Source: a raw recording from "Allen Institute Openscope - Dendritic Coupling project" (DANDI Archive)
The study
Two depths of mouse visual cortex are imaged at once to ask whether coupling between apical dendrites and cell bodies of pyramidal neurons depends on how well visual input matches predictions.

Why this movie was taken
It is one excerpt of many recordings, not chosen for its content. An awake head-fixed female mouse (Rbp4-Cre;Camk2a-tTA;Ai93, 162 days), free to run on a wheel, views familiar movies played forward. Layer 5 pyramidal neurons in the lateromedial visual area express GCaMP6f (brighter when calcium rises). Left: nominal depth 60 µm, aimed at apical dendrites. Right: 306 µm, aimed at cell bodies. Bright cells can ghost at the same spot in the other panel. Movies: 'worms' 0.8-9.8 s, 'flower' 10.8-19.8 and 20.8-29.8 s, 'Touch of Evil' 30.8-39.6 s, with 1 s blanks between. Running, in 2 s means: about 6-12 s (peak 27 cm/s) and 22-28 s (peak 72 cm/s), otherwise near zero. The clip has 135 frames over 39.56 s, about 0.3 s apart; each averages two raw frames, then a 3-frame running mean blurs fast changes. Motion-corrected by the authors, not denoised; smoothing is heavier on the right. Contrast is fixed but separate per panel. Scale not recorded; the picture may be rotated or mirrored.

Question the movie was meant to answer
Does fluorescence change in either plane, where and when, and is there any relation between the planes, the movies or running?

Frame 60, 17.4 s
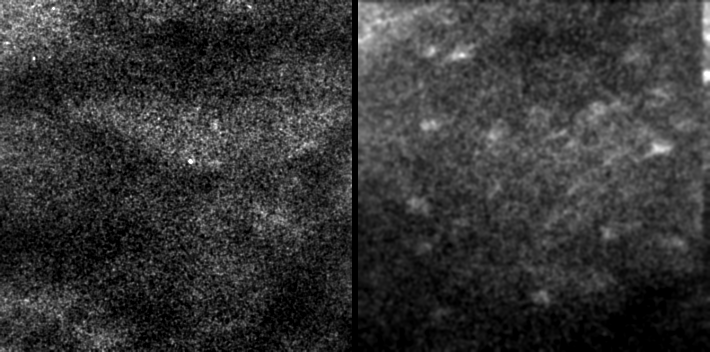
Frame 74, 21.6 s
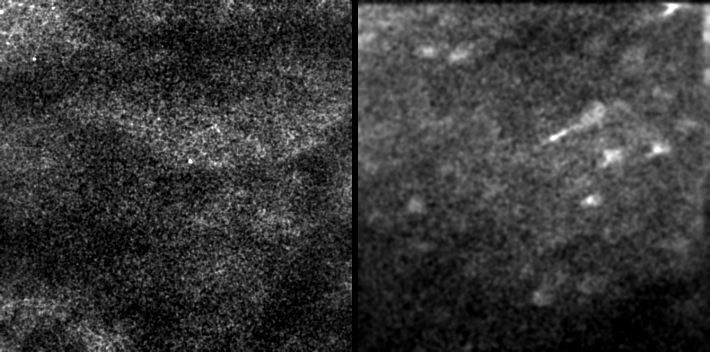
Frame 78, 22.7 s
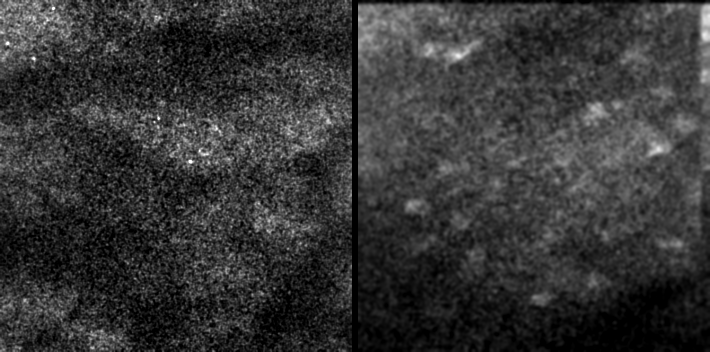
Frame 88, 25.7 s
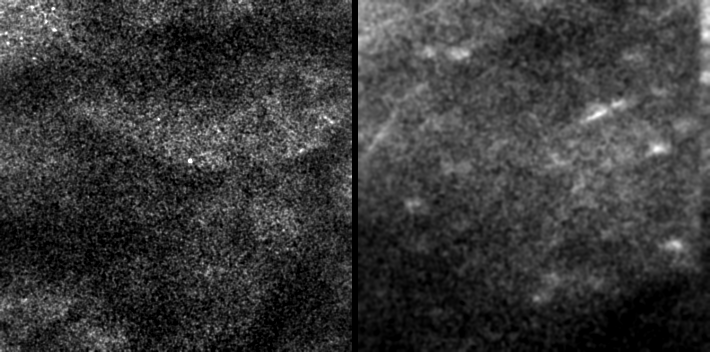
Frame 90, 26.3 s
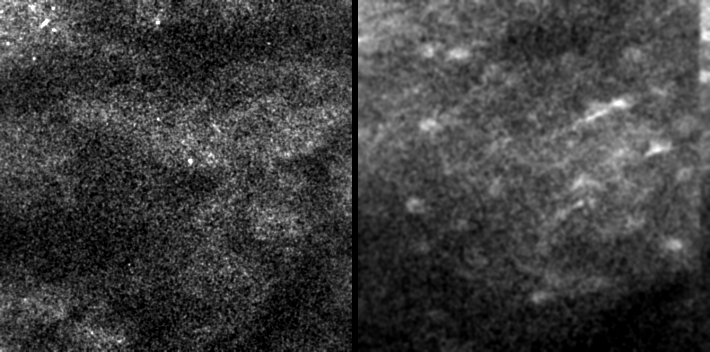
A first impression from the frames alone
A tuft group may be locked to one point in 'flower', faint at rest and strong during running. Seen: this group was only just above noise at 14.2-14.8 s (mouse still) and clear at 24.2-25.1 s (running fast). Both windows begin about 3.4 s into 'flower', an alignment the notes recorded separately but did not connect. Inference: the same scene may drive these branches weakly at rest and strongly during running, as state-dependent gain on tuft input would. A running-only explanation would not predict the matching movie time. The group also lit at 8.0 s in 'worms' during running, so it is not specific to 'flower'. The faint first event and possible depth shift during running are the main weaknesses.

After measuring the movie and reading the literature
Scene-locked, running-boosted dendrite response not established
Three fine-branch sites in a mouse's visual cortex flashed together twice strongly during running and twice faintly at rest; one of the two faint flashes matched a strong one in movie time, but the other, nearly as bright, had no match, so a link to the scene is unproven.

The decisive test, every 'flower' repeat in the session split by running speed with measured depth shift, cannot be run on these clips. The test that could be run came out against the claim: of two faint resting events, one of two matches a strong running event in movie time.

The first reader proposed that a group of tuft branches answers one point in 'flower', faintly when the mouse is still and strongly when it runs. The branches are real. A mask drawn only from 24.2-25.1 s isolates three sites, including the branch at the field edge, and they are visibly lit at 8.0 s too. That they belong to one layer 5 neuron, or a few co-active ones, is inferred.

The faint event at 14.2-14.8 s is also above noise. It exceeds all 71 other rest windows, though these overlap, and one random mask placement in a thousand reaches it. In 15 non-overlapping rest blocks it still ranks first, with 17.4 s second. So the reader's first refutation test was narrowly passed.

But 17.4 s, also at rest, is nearly as bright (+22 grey levels against +25). It falls 6.6 s into the first showing, and nothing happens there in the second, although the mouse was running. One of the three sites is brighter at 17.4 s than at 14.5 s, and the edge site is almost as bright at 38.7 s, in another movie. Chance alone gives a match within 0.3 s 13% of the time, or 7% within 0.15 s; the true offset is about 0.03 s. The two showings correlate slightly better when 24.5 s is rotated onto 17.4 s (0.64) than when aligned (0.59, or 0.61 one frame away).

Both running bouts (2 of 2) contain a strong event (correlation p=0.03), which fits locomotion raising tuft activity in V1 (PMC6974354). With a mask drawn at 8.0 s, the running event is 2.2 times the faint one.

Could processing have made this? Averaging and the 3-frame mean blur timing and merge neighbours but do not make the three sites recur; a 39.6 s excerpt with one showing per state is exactly what lets a coincidence look like locking. Motion correction leaves depth untouched: anatomy dips slightly in both strong events, so a focal shift may inflate them.

Other recordings show no discrete tuft repeat in 0 of 2 usable pairs, but they are another area. No paper of this dataset was found. Verdict: sparse co-active tuft events, larger in running, with one coincident pair; cause untested.

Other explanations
(1) Scene-locked tuft input with running gain (the reader): about 13%. For: offset 0.03 s, same sites. Against: 1 of 2 rest events unmatched; one rest and one running showing only; wider pattern does not repeat. Test needed: all 'flower' repeats split by speed; cannot be run on the clips.
(2) Axial shift in running causes or inflates strong events: about 12%. For: anatomical correlation dips at 24.2-25.1 s (left 0.933 against rest 0.940 +/- 0.006; right 0.884 against 0.918 +/- 0.019) and at 8.0 s (0.933, 0.906); one left-plane component correlates -0.44 with the trace, which may be the signal itself or motion. Against: the correlation proxy itself gives -0.09/-0.07 with the trace; running continued after the sites dimmed; rest events had normal anatomy. No z-stack, so not excluded. Lateral shift within 0.3 px left and 0.5 px right in sampled frames.
(3) Noise, 3-frame smoothing and picking the window afterwards: about 3% for the existence of 14.5 s.
(4) Crosstalk from the deeper plane: about 2%; left-right r -0.28 to 0.07 at four sites.

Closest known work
NEAREST OPENED: PMC6974354 (keyword passages), V1 layer 5 tufts. Same: widespread correlated tuft transients; visual stimulation and locomotion each raise tuft dF/F, no interaction on log data (compatible with multiplicative gain). Differs: gratings and darkness, V1, no movie-time locking in the passages read. Left as new: only whether one tuft group answers the same movie instant at rest and in running, which this clip does not establish.
PMC8397750 (opened, passages): V1 L2/3 somata have episodes stable in movie time, unstable in gain across weeks. Differs: somata, weeks.
PMC10860604, PMC10192216 (opened, passages): distal dendrites and somata, no natural-movie timing seen.
PMC11281783 (not opened): cholinergic locomotion signal enhancing layer 5; possible mechanism only.
PMC7318612 (not opened): z-motion artefacts in behaving mice.

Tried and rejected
Masks from 24.2-25.1 s, 8.0 s and both, five thresholds each; with looser 8.0 s masks 17.4 s beats 14.5 s. Two control masks from other running moments show no 14.5 s peak. 1,000 random mask shifts. Leave-core-out mask, single-site values, independent mask for amplitude, non-overlapping rest blocks, saturation: the edge site is 51% saturated at 24.6 s, so its peak is underestimated; the other two are not saturated. Whole-plane flower-1/flower-2 similarity: tuft plane about -0.01 at 3.4-4.3 s; the same measure finds 0.19 in the cell-body plane about 0.7 s into both showings, the clip's highest pair. The tuft-plane measure has no visible positive case, so its null is weak. Motion and focus, crosstalk. The diffuse match in rec_15984290 was dropped.

